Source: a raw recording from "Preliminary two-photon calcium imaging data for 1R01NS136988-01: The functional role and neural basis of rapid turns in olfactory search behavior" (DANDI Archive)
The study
The authors ask how mechanosensation contributes to estimating self-rotation during rapid flight turns (saccades) in Drosophila. GLNO neurons relay self-motion information through the paired noduli to the EPG compass neurons of the central complex, which track heading. Tethered flying flies were imaged during mechanical or visual stimulation simulating rotation at different speeds.

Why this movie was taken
It is one of many sessions across flies, this one with visual yaw motion, in a 3-day-old female (sub-16; UAS-GCaMP7f; UAS-tdTomato x R76E11-Gal4). The two noduli lie one above the other; which is the fly's left is not stated. Left panel: GCaMP7f, brighter with calcium. Right panel: tdTomato, an activity-independent reference, same field. The file's channel labels appear swapped; panel identity was inferred from the signals. The excerpt lasts 59.62 s (131 frames, about 0.46 s apart, each averaging 6 raw frames acquired at about 13 Hz), from raw frames 1426-2211 of 2530. Background was subtracted and the image smoothed; contrast is fixed separately for each panel. Motion and bleaching are uncorrected. Stimulus times, wing movements and scale are not available, and the picture may be rotated or mirrored.

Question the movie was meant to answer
Does calcium in the GLNO neurons of the two noduli change during visual yaw motion in flight, and how do the two sides compare?

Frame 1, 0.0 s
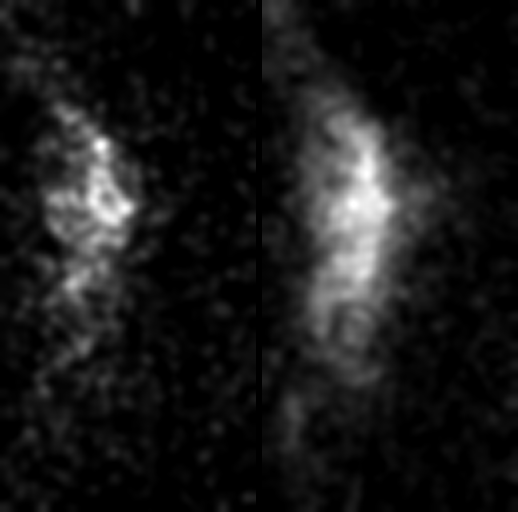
The GLNO neurons filmed here carry self-motion signals from the lateral accessory lobe and gall into the noduli, a pair of small neuropils on either side of the midline; their arbors in the nodulus are mostly boutons, so output (PMC6283239). From other work, they contact PEN neurons there (PMC9477501), which carry turning-velocity signals and push the EPG compass bump around the ellipsoid body (PMC5440168), so an imbalance between the noduli could tell the compass which way, and how fast, the fly is turning. The experiment asks whether visual yaw in flight, normally a sign that the body is rotating, shifts calcium differently on the two sides.

At this moment calcium is higher in the upper nodulus: GCaMP7f is strong in a looped patch of its neurites, where tdTomato also marks dense labelling, while the lower nodulus carries a weaker signal, about two thirds as strong on average. The tdTomato reference shows GLNO arbors extending through both noduli, so the lower one is labelled but comparatively quiet. tdTomato is also somewhat brighter in the upper nodulus, so more membrane or better focus there probably explains part of the difference. Since the stimulus timing is unknown, one frame cannot separate a turning response from a resting bias between the sides; what follows in each nodulus, against steady tdTomato, will be the test.

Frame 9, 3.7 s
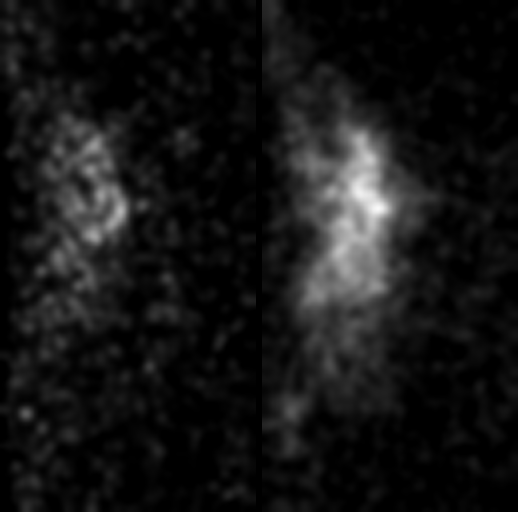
The GLNO neurites in the upper nodulus stay active for about three seconds, with a peak part-way through, and then begin to quiet down, while those in the lower nodulus do not join in. GCaMP7f in the upper nodulus is already weaker by 0.5 s, recovers a little, peaks at 1.8 s nearly a fifth above the starting level, is still raised at 3.2 s and fades to a dim patch by 3.7 s. Lower GCaMP7f drifts down over the same time. Calcium held up for this long probably needs continuing firing that varies in strength, rather than one burst being cleared.

tdTomato also brightens slightly at 1.8 s and is dimmer by 3.2 s, so movement through the focal plane probably contributes to the peak, but tdTomato barely changes between 3.2 and 3.7 s, so the last fall is real. One-sided activity is what a turn signal could look like, though spontaneous activity or the fly's own steering would also fit.

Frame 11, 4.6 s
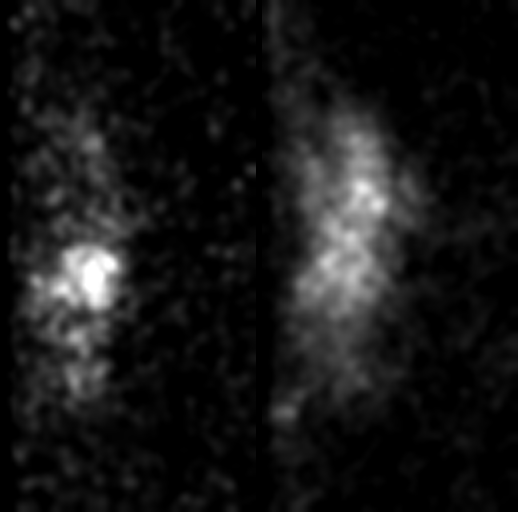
The GLNO neurites in the lower nodulus now become strongly active while those in the upper nodulus stay quiet, reversing the balance between the two sides. GCaMP7f in the lower nodulus is near background at 3.7 s, forms a distinct patch by 4.1 s, and is brighter than anything seen so far by 4.6 s, with weaker signal extending further down the arbor. In the upper nodulus it fades a little further.

tdTomato shows no matching surge in the lower nodulus, so calcium entry during firing explains the rise far better than tissue moving into focus. The lower side's earlier quiet therefore reflected its activity state, and a fixed bias toward the upper nodulus becomes unlikely.

Each side having its own active period fits neurons tuned to opposite turn directions, which would give the downstream PEN neurons a signed velocity signal. A reversal in the visual yaw could have driven the switch, but so could the fly's own steering; a single alternation cannot tell them apart.

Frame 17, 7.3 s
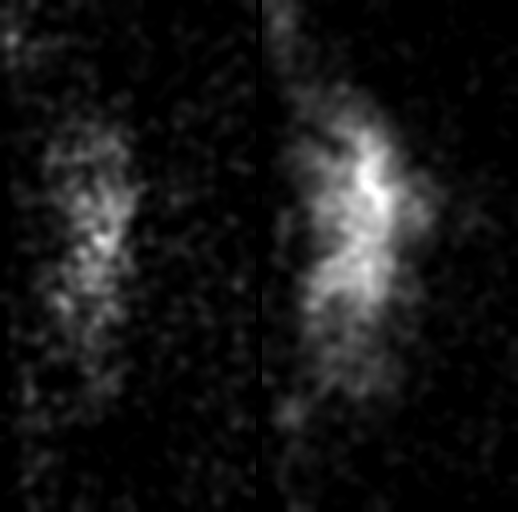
The GLNO neurites in the lower nodulus hold their high calcium for about two seconds, then largely lose it. GCaMP7f there stays strong until 6.0 s, is somewhat weaker by 6.4 and 6.9 s, and drops to a dim, diffuse signal by 7.3 s. A brief burst would have decayed sooner, so these neurons probably kept firing throughout the plateau. The late fall is quick enough to suggest that firing stopped or was inhibited, leaving calcium to be cleared.

tdTomato becomes brighter in both noduli at 7.3 s, so the lower nodulus has not simply left focus. The upper nodulus gains some GCaMP7f at the same moment, bringing the two sides close to balance, but the tdTomato rise could account for part of that gain.

Sustained one-sided activity is what PEN neurons would need to keep moving the compass bump during a prolonged turn. Whether the drop marks the end of visual yaw, or a change in steering, remains unknown.

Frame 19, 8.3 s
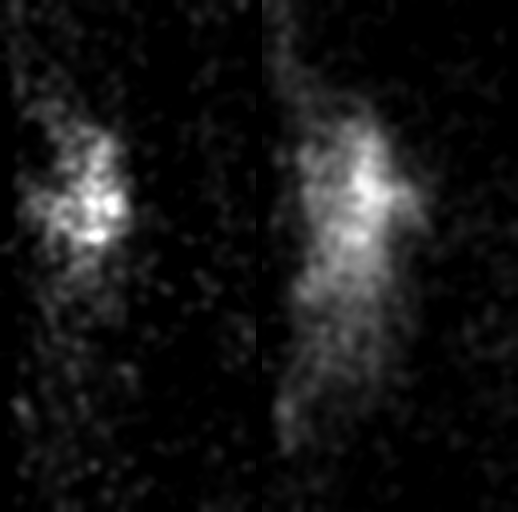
The GLNO neurites in the upper nodulus now take over, so the balance swings back to the side that was active at the start. GCaMP7f there is dim at 7.3 s, moderate at 7.8 s and strong by 8.3 s, while in the lower nodulus it falls to a faint residue. tdTomato in the upper nodulus does not rise over this second, so increased firing and calcium entry are the likely cause. In the lower nodulus tdTomato dims somewhat, so focus may exaggerate the calcium loss there.

The weak upper gain at 7.3 s may therefore have been the start of this response, although its share of focus change remains unclear. The handover passes through near balance as one side's calcium clears and the other's builds. A second reversal strengthens the case for opposite tuning, probably from inputs that prefer opposite rotations; inhibition between the sides is also possible. Reversing visual yaw or the fly's own alternating turns could both drive it.

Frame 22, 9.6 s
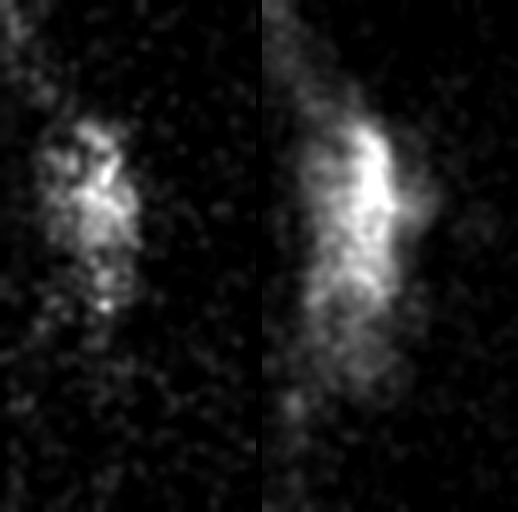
The GLNO neurites in the upper nodulus hold raised calcium for roughly a second, and may be starting to quiet. GCaMP7f there is strong from 8.3 to 9.2 s and holds nearly level at 9.6 s. tdTomato brightens over the same time, most clearly at 9.6 s, so better focus or more membrane in the plane should have raised GCaMP7f. Its failure to rise suggests that calcium per unit of neurite is falling slightly, through slower firing and continuing clearance.

The plateau shows that the upper side, like the lower side before it, can hold its activity beyond a brief burst, as a signal for a continuing turn would need.

The lower nodulus stays much quieter. A few faint spots appear near its border with the upper one at 9.6 s, but tdTomato rises there too, so this is not yet evidence of another reversal.

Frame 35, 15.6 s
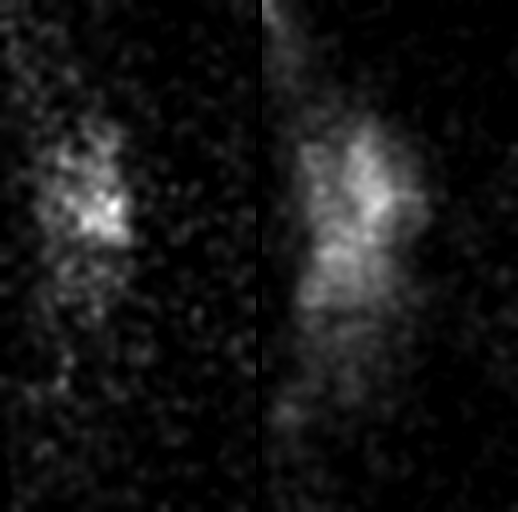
The GLNO neurites in the upper nodulus dip briefly, surge again, partly subside and then become moderately active, without the lower nodulus taking a turn in between. GCaMP7f there dips at 10.1 s, peaks at 11.5 and 11.9 s, drops to about half by 12.8 s, is still patchy at 13.8 s, and recovers through 14.7 and 15.6 s. tdTomato at 11.5 s is no brighter than at 9.6 s, and by 15.6 s it has dimmed, so calcium entry explains both rises better than focus does. The quieting I suspected at 9.6 s was therefore only a brief lull.

The lower nodulus stays faint throughout. Even at 12.8 s upper GCaMP7f remains clearly above the level it had during the lower side's episode, so the upper neurons slackened rather than stopped. A partial fall on one side thus need not bring in the other. This says little about mutual inhibition, because the upper side may have stayed active enough to suppress its partner. The rise and fall on one side probably reflect a drive that varies in strength while keeping its direction, such as successive yaw episodes or steering bouts the same way.

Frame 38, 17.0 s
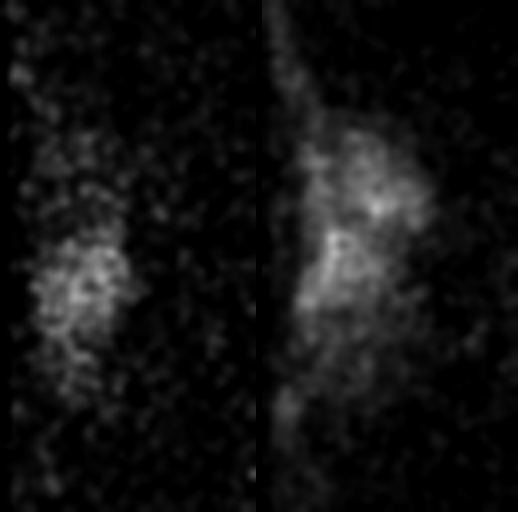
The GLNO neurites in the lower nodulus become active again, about ten seconds after their first episode, as those in the upper nodulus quiet down. Upper GCaMP7f fades through 16.1 and 16.5 s while tdTomato there holds steady, so calcium is probably being cleared as firing slows. At 16.5 s the sides are nearly balanced, with only a small patch brightening in the lower nodulus; by 17.0 s GCaMP7f fills that nodulus and reaches weakly down the arbor, much as in its first episode.

tdTomato in the lower nodulus changes texture at 17.0 s but brightens too little to explain this rise. It dims in the upper nodulus, so focus may deepen the last part of the loss there.

The upper side begins to fall before the lower side clearly rises, so suppression by the lower side is not an obvious trigger. Withdrawal of one directional drive followed by onset of the opposite one fits better, although sensor lag blurs the order. Whether visual yaw or steering reversed remains unknown.

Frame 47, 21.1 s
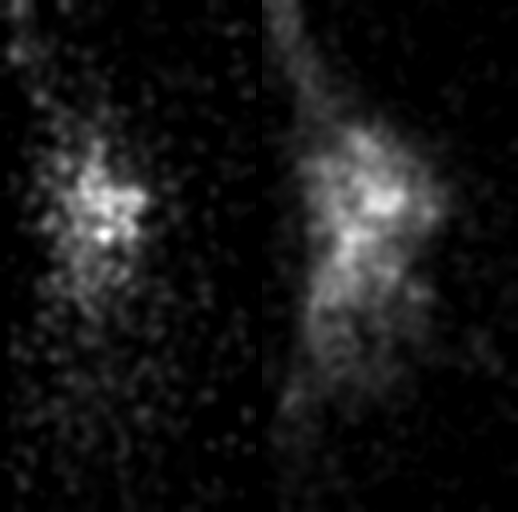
The GLNO neurites in the lower nodulus stay active for more than three seconds, and then activity passes back to the upper nodulus. Lower GCaMP7f peaks at 17.9 s, remains strong at 18.3 s, weakens at 19.3 and 19.7 s and recovers by 20.2 s. tdTomato there also dims by about a fifth in the middle, so the dip could be slower firing, focus or both. Like the first, this episode outlasts a single brief burst and probably reflects continued drive.

By 21.1 s GCaMP7f is strong across the upper nodulus to its border with the lower one, where a weaker residue remains, probably calcium still clearing. tdTomato shows the noduli in nearly the same place, so the active side has changed rather than the tissue having slid. It is only slightly brighter in the upper nodulus, while GCaMP7f there more than doubles within half a second, so focus adds little to that rise.

With both sides having now been active twice or more, a signed turn signal remains the best reading, though visual yaw and self-steering are still inseparable.

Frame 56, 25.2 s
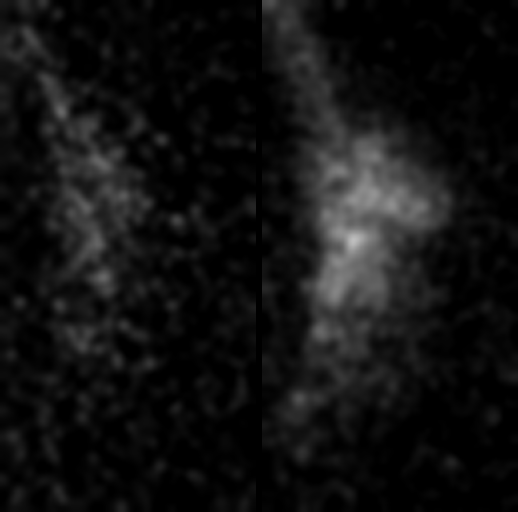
The GLNO neurites in the upper nodulus stay active for about four seconds, with a dip and a second surge, and then fall quiet together with the lower side. GCaMP7f there weakens to 22.5 s, climbs back by 23.8 s almost to its level at 21.1 s, is still raised at 24.8 s and is dim by 25.2 s. tdTomato is no brighter at 23.8 s than at 22.9 s, so renewed firing and calcium entry probably explain the surge. The final loss is large for half a second; tdTomato also dims and shifts in the upper nodulus, so focus may exaggerate a real fall.

In the lower nodulus, the residue from its last episode is gone by 21.6 s and no new activity follows, although tdTomato shows its arbors still in view. The uneven upper plateau fits a drive that varies in strength while keeping its direction, through changing yaw speed or repeated steering bouts. At 25.2 s both sides are near their lowest levels together, so quiet on one side does not by itself release the other, which weakens a strict seesaw of mutual inhibition. This could be a pause in turning or the start of another handover.

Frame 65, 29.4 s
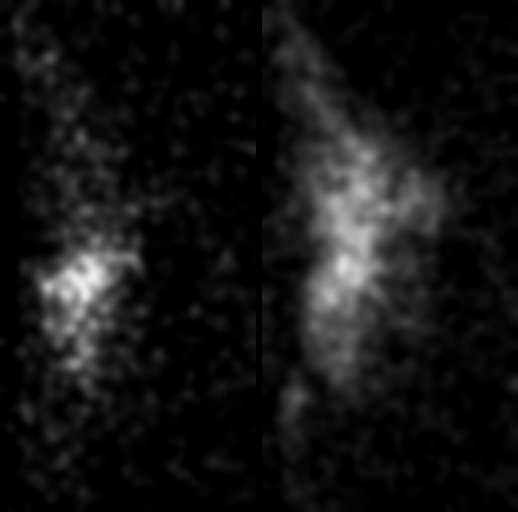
The GLNO neurites in the two noduli now trade activity faster than before, with the balance passing to the lower side, then the upper, then the lower again within about three seconds. The joint lull lasts through 25.7 s, after which GCaMP7f forms a moderate patch in the lower nodulus at 26.6 s that is already fading by 27.5 s. The upper nodulus rises moderately at 28.0 and 28.4 s, and by 29.4 s it is faint while the lower one is strongly active. tdTomato keeps both noduli in view and shows no matching alternation, so calcium entry during firing explains these swings better than focus does.

The first two episodes are weaker and shorter than the earlier plateaus, so the neurons probably vary their response in strength and duration as well as side, as graded turn signals might. Such uneven timing makes a visual yaw of fixed, regular alternation a less likely sole driver; brief steering turns or a varied stimulus would both fit.

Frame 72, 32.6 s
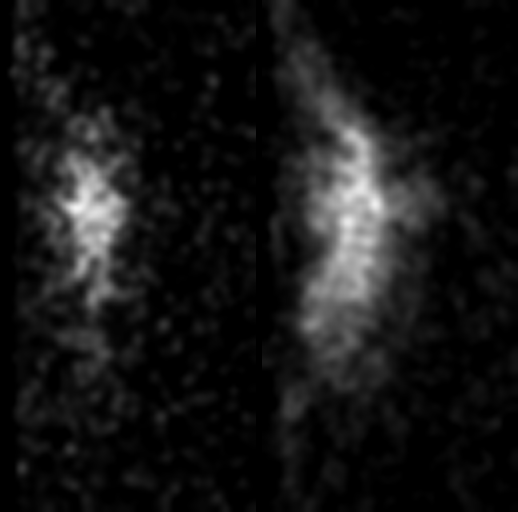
The GLNO neurites in the lower nodulus hold high calcium for just over two seconds, then shut down quickly as activity passes to the upper nodulus. Lower GCaMP7f climbs further by 29.8 s and stays strong through 31.6 s. By 32.1 s it has lost about half of its rise but still leads the upper side, and by 32.6 s only a weaker residue remains. tdTomato there dims far less, so focus cannot explain the loss. Such a steep fall after a plateau suggests that firing stopped almost at once, leaving calcium clearance and sensor decay to shape the decline. The lower side's earlier episodes ended at a similar pace, so this quick ending seems to be its usual one.

By 32.6 s GCaMP7f is strong in the upper nodulus. tdTomato changes little there, so the rise is real calcium entry.

The rapid alternation has therefore given way to a longer lower-side episode. Its handover, with one side falling as the other builds, fits a sharp reversal of directional drive, with inhibition between the sides still possible.

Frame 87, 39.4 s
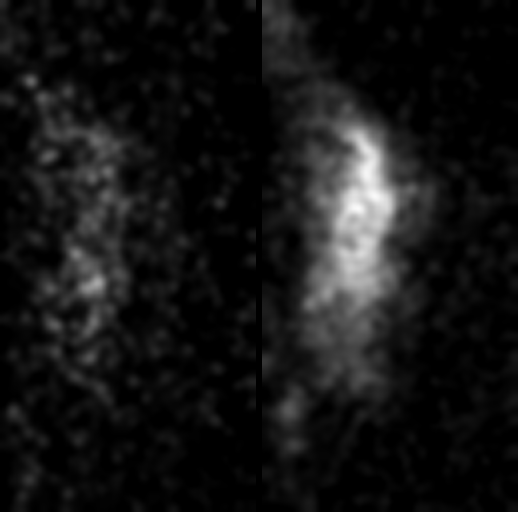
The GLNO neurites in the upper nodulus stay active for about six seconds, one of their longer episodes, and then fall quiet. GCaMP7f there remains strong at 33.9 s, dips at 34.9 and 35.3 s, surges by 35.8 s, then weakens through 37.1 and 38.5 s until only a faint signal is left at 39.4 s. tdTomato is no brighter at 35.8 s than during the dip, so renewed calcium entry best explains the surge. From 37.6 s tdTomato in the upper nodulus brightens while GCaMP7f does not, so the decline is a real fall in calcium, with firing probably slowing before it stops.

In the lower nodulus, the earlier residue clears by 33.9 s and the side stays quiet until a small, weak patch appears at 39.4 s. This resembles the near balance before the handover at 17 s, but similar lulls have also led nowhere. Such a long episode on one side, beside the rapid swings around 28 s, suggests that the directional drive varies widely in duration.

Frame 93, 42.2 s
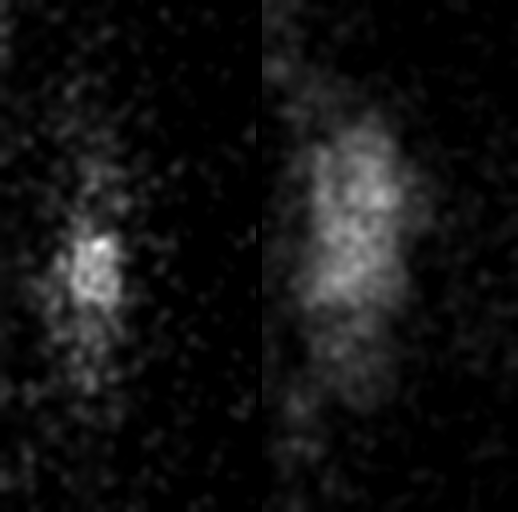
The GLNO neurites in the lower nodulus become active in two steps, so the weak patch at 39.4 s was the start of a handover, although a hesitant one. GCaMP7f there reaches a moderate level by 39.9 s, slips back through 40.4 and 40.8 s, then climbs to a clear peak at 41.7 s and is still raised at 42.2 s. tdTomato is dimmer at 41.7 s than at 39.9 s and fades further by 42.2 s, so the stronger rise reflects calcium entry and is probably underestimated. The first, smaller rise could owe a little to focus.

The upper nodulus stays faint throughout. It had become quiet only about half a second before the first lower step, which is close to the frame interval and to the sensor's lag, so the order cannot say whether lower activity helped to suppress it or a separate drive was withdrawn. The upper side's failure to return during the dip between the two steps shows only that partial lower activity did not let it back in. The faltering onset could mean a weak or brief turn signal followed by a stronger one in the same direction, from visual yaw or steering.

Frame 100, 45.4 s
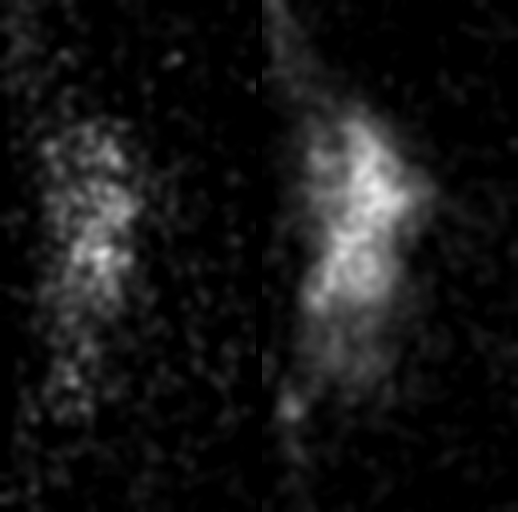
The GLNO neurites in the lower nodulus keep their activity going for about three more seconds, with one shallow dip, before the two sides come close to balance. GCaMP7f there weakens by about a quarter to 43.1 s but stays well raised, recovers by 44.0 s and holds through 44.9 s. tdTomato in the lower nodulus changes little between 43.1 and 44.0 s, so renewed firing and calcium entry best explain the recovery. As with the upper side's earlier surges, the drive seems to weaken and return without changing direction.

By 45.4 s lower GCaMP7f has dropped sharply although tdTomato there holds up, so calcium is really being cleared as firing slows or stops. The upper nodulus gains moderate, patchy GCaMP7f in the same half second, rising by about 70% while tdTomato there brightens by only about a tenth, so most of the gain is calcium entry. The balanced moment is therefore probably a handover in progress, with the upper neurons recruited while lower-side calcium is still clearing.

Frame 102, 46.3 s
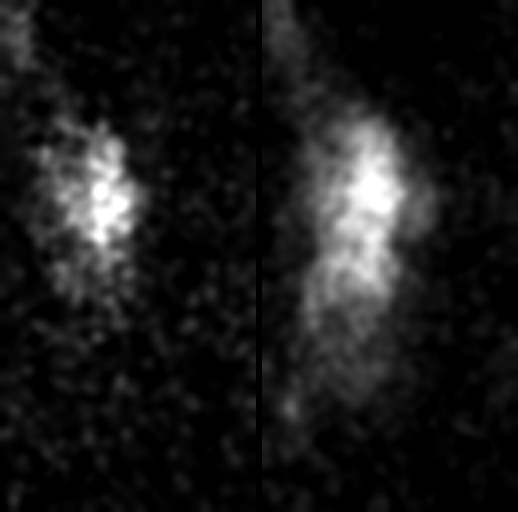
The GLNO neurites in the upper nodulus complete the handover that was in progress at 45.4 s. GCaMP7f concentrates in the upper nodulus by 45.9 s and is stronger and broader by 46.3 s, while the lower nodulus keeps only a weak, speckled residue. tdTomato also brightens clearly in the upper nodulus, so focus inflates the rise, but the GCaMP7f gain is several times larger. The lower side loses GCaMP7f while its tdTomato holds up, so calcium is really being cleared there as firing stops.

At 46.3 s GCaMP7f also appears in the labelled process running away from the upper nodulus. This is possibly the neurite tract of the same active neurons, although tdTomato is slightly brighter there too.

Unlike the handover near 40 s, this one overlaps, with the upper side recruited before lower calcium has cleared. That fits a quick reversal of directional drive, from visual yaw or steering, with inhibition between the sides still possible.

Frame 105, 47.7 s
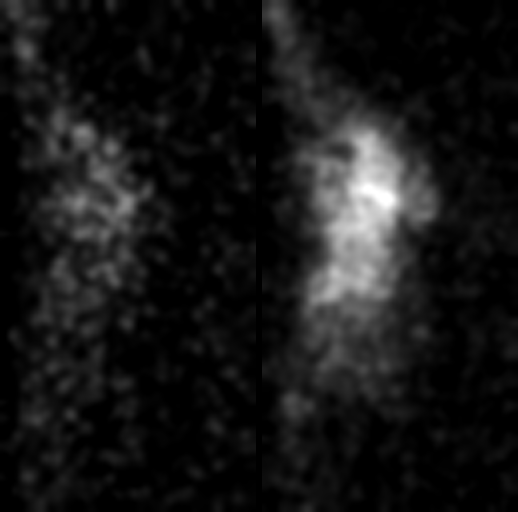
The GLNO neurites in the upper nodulus quiet down soon after taking over, making this one of their shorter episodes. GCaMP7f there declines stepwise from its peak at 46.3 s, through a still-raised level at 46.8 s and a patchier one at 47.2 s, to a dim, diffuse signal at 47.7 s. tdTomato keeps the nodulus bright and in place, with only slight dimming, so calcium is really falling. A decay spread over more than a second fits a brief burst whose calcium is cleared as firing slows or stops, without the plateau that sustained drive produced earlier.

The lower nodulus stays faint, with no more than weak speckle along its arbor at 47.7 s, so the two sides come close to balance without a handover yet. The drive for one turn direction has probably lapsed before the opposite one arrives.

The process leading away still shows a small GCaMP7f spot at 47.7 s, but its faint signal is too noisy to judge in one frame. Over the episodes so far it has been stronger, for its tdTomato, when the upper nodulus is active and weakest when the lower one is, so it probably does belong with the upper side's neurons.

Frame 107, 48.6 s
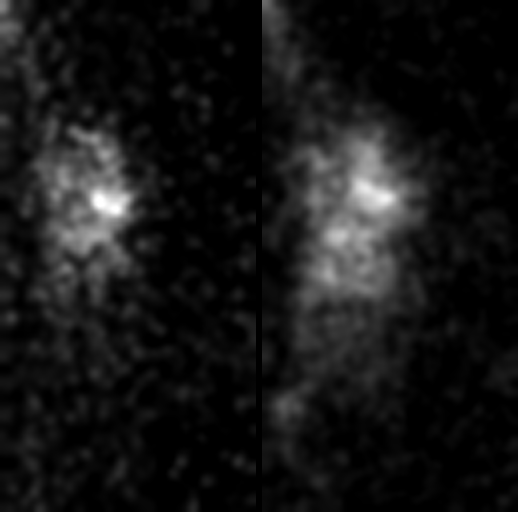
The GLNO neurites in the upper nodulus fire again after less than a second of near balance, so the lull at 47.7 s ended without a handover. GCaMP7f there jumps by 48.2 s and remains raised at 48.6 s, somewhat less intense but spread more evenly toward the border with the lower nodulus. tdTomato dims across both noduli over this interval, most clearly by 48.6 s, so calcium entry explains the rise and focus probably hides some of it. My expectation at 47.7 s that the opposite drive would come next was wrong: the same side was recruited again.

The strongest GCaMP7f lies where tdTomato is also densest, so this hot spot probably marks tightly packed neurites or large terminals more than a separately active subset of cells.

The lower nodulus stays faint. A pause followed by renewed drive in the same direction resembles the upper side's earlier surges, and would fit repeated steering bouts or an interrupted visual yaw.

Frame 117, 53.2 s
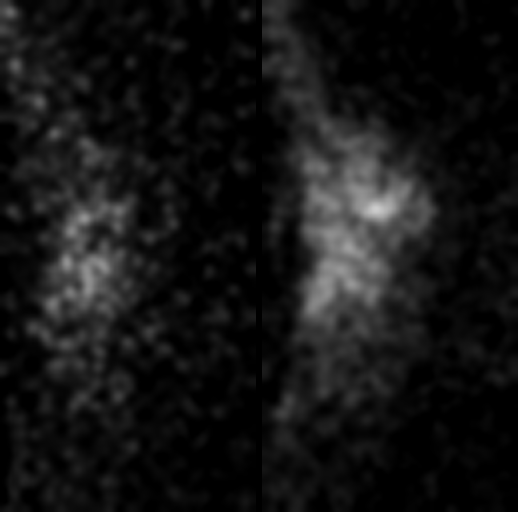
The GLNO neurites in the upper nodulus reach a new peak, hold their activity for about three more seconds at a slightly lower level, and then stop abruptly as those in the lower nodulus come on. GCaMP7f in the upper nodulus is strongest at 49.5 s, eases by 50.0 s, stays moderate through 52.3 and 52.7 s and is dim by 53.2 s. tdTomato brightens at 49.5 s, so focus inflates that peak, and it dims by more than a quarter by 52.7 s, so most of the apparent slow decline is movement out of the plane. Set against tdTomato, calcium slips only a little over those three seconds and then falls by more than a third within half a second.

Firing therefore probably continued, perhaps weakening slightly, until a quick withdrawal of the directional drive, much as the lower side ended near 32 s.

The lower nodulus stays faint until 52.7 s and then roughly doubles its GCaMP7f by 53.2 s, when it leads the upper side, while tdTomato there brightens by only about 15%. This is calcium entry at the start of a handover, still at a moderate level.

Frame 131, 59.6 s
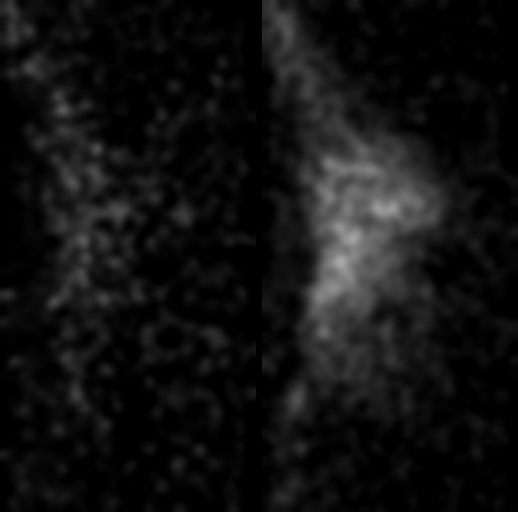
The GLNO neurites in the lower nodulus complete the handover begun at 53.2 s, those in the upper nodulus answer with a brief episode, and then both sides fall quiet. Lower GCaMP7f is strong by 53.7 s, dips briefly at 54.1 s, holds a plateau through 56.0 s and has lost more than half of its rise by 56.4 s. tdTomato there varies by far less, so firing and calcium entry explain the plateau. GCaMP7f is strong across the upper nodulus at 57.3 s although tdTomato is no brighter, and is dim by 58.7 s. At 59.6 s only faint signal remains while tdTomato still marks both noduli, only about a tenth dimmer in the upper one than at 57.3 s, so calcium has really fallen.

Over the minute, calcium rises mostly in one nodulus at a time, with a few joint lulls but no strong joint activity. Opposite directional tuning probably explains this; in other work PEN activity flips between the noduli in the same way as walking flies turn in the dark (PMC5440168), so self-generated turns could produce it too. Without stimulus and wing records, visual yaw cannot be separated from self-steering.

